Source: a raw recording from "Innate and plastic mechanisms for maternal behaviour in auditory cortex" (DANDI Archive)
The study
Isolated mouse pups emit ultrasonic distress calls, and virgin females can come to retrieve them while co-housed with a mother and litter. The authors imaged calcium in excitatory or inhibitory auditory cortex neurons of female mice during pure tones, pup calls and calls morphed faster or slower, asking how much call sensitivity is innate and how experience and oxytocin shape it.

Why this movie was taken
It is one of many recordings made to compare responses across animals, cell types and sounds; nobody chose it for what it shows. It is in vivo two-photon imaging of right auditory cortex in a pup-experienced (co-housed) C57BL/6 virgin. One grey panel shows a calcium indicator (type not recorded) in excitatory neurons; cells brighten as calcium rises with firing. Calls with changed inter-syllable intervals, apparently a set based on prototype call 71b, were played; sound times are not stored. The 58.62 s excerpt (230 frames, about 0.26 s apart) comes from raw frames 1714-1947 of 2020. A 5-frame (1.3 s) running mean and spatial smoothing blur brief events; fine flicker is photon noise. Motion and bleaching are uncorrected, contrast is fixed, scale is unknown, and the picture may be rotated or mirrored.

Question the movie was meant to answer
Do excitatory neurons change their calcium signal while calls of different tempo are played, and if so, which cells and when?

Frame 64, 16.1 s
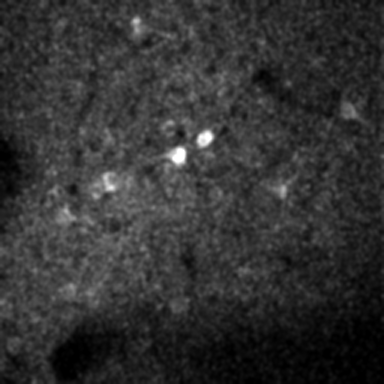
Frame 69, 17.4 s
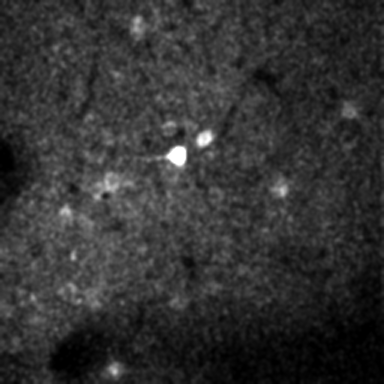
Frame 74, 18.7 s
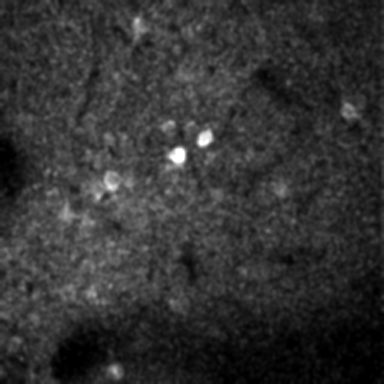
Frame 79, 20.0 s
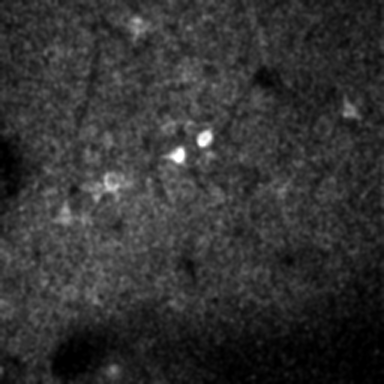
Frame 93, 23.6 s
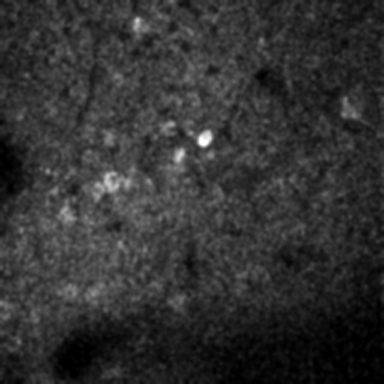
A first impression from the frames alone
Three widely separated excitatory neurons and several small processes become active within about a second, with one soma lagging. Seen: between about 15.6 and 17.7 s the brightest neuron returns to saturation, the neuron with radiating dendrites peaks near 16.9 s, and a previously invisible soma beside the dark region appears from about 16.4 s and peaks near 17.7 s. Neighbouring cells keep their outlines. Established: spiking raises indicator signal in soma and dendrite. Inference: a shared input recruited a small, distributed set. The late soma could reflect a recruitment sequence, later firing within the same drive, or slower indicator kinetics in that cell. A call, an internal burst or a change in arousal could be the trigger.

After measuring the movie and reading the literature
Brief group firing, with one cell starting later
Once in a one-minute clip, three well-separated hearing-cortex cells and two tiny spots in one pup-experienced mouse lit up one after another within about 1.3 seconds, but the order did not repeat, so this looks like an ordinary short burst of activity rather than a fixed sequence.

The test that would name the cause, alignment to sounds or behaviour, cannot be run: neither is stored. The tests of a repeatable sequence came out against it. What remains is one event in one clip.

Seen: three excitatory neurons far apart brighten close together at about 16.4-17.7 s, as the first reader described. The brightest cell, which had been fading, and the cell with radiating dendrites, intermittently active before, start in the same original frame. The soma by the dark region starts 0.5-0.8 s later; its half-rise trails the dendritic cell by 2.7 frames (95% 2.4-3.2). Two lower-left spots start about 1.0 and 1.3 s after the first cells.

Processing: the 1.3 s running mean acts equally on all cells, so it blurs onsets and hides spike timing but does not create an order; undoing it keeps the lag. Clipping at the display ceiling makes the brightest cell's half-rise look early, so its lag is overstated; the lag against the dendritic cell is the safer number. The excerpt is 230 of roughly 2,000 frames and could hide repeats. Motion and focus are steady. A slow indicator in the late soma does not fit, since its rise is alike in five of five events.

Chance: four of ten onsets, from seven merged regions, fall within five frames; shifted trains give 1.95 on average, p=0.0024. This holds at detector thresholds 5-7 (p<0.03) but fails at 8 (p=0.41-0.42), so chance overlap keeps about 30%. Clustering of some cells also occurs in three of five other movies, including one with tones, and not in two.

Sequence: at frames 106-111 the three cells rise weakly again in reversed order, and that co-rise is itself only p=0.06. In two same-field movies the trio does not coincide beyond chance (0 of 2). None of the late soma's four other strong events accompanied a strong rise of either partner.

Untested: call, internal burst or arousal. The frame fits a trial grid that I guessed afterwards, but events do not align to it across movies. Shared input is inference.

The source paper could not be read. The nearest paper opened, PMC6737089, already describes brief, variable co-active groups in mouse auditory cortex, spontaneous and sound-evoked. Left as new is one unrepeated lag. Verdict: ordinary population activity, low interest.

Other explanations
The trigger options (1, 2) lie within the kept explanation; 3-5 compete with it.
1. Evoked by a call (trigger; untested). For: frame 65 is raw frame 1780 = 20+44x40, and lengths 1220 and 2020 for what look like three- and five-stimulus sets would fit 40-frame trials. Against: that grid is my guess, made after seeing the event; events in the five call movies, including this one, show no alignment at 40 or 20 frames (p=0.62, 0.35); neuropil periodicity in this clip, maximum at 39 frames, has search-corrected p=0.24, although the uncorrected value at 40 frames alone was below 0.0025.
2. Spontaneous burst, arousal or movement (trigger; untested). For: no demonstrated stimulus locking. Against: no tissue shift; no behavioural record. I cannot rank 1 against 2.
3. Chance overlap of independent cells, about 30%. For: few ROIs; A and C active earlier in the clip; p=0.41-0.42 at threshold 8; non-recurring set. Against: p=0.0024 and p<0.03 at thresholds 5-7.
4. Plane jump or display artefact, under 5%. Against: checks.
5. Lag from slow indicator in D, under 10%. Against: checks. Sub-threshold early spikes in D are not excluded.

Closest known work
Nearest: PMC6737089 (opened at passages). Two-photon imaging of mostly pyramidal neurons in awake mouse A1, layers 4 and 2/3; ensembles active within or over successive imaging windows, of very variable size, spontaneously and with tones. Same: brief co-active groups, spread over windows. Differs: 30 Hz, GCaMP6s, known sound times, 12 mice, no pup experience. Left as new: only one unrepeated lag in a co-housed female, without a sound log; nothing general.
PMC4168681 (opened at passages): slice; most spiking after thalamic stimulation falls in brief network events, with variable supragranular involvement. Differs: slice, millisecond timing.
PMC8387235 (opened at passages): co-housed virgins' left auditory cortex responds more to calls up to retrieval onset; no co-activation result in the passages read.
Not opened, abstracts only: PMC12685297 (repeats of a sound activate differing ensembles), PMC8186908 (all-or-none population responses), PMC8057817 and PMC13725235 (offset responses).

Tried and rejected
Plane jump: shifts and static image steady. Slow kinetics in D: same rise in 5 of 5 events. Trial grid of 20 or 40 frames: no alignment across movies. Fixed A-C-D order: reversed at f106-111. Fixed set: 0 of 2 same-field movies. Global neuropil surge: masked neuropil stays at 214.5-222.4 units over f56-90. Unmerged coincidence test (p<0.0005) counts A twice and is not used.
Against my own reading: threshold 8 gives p=0.41-0.42; clustering absent in 2 of 5 movies.

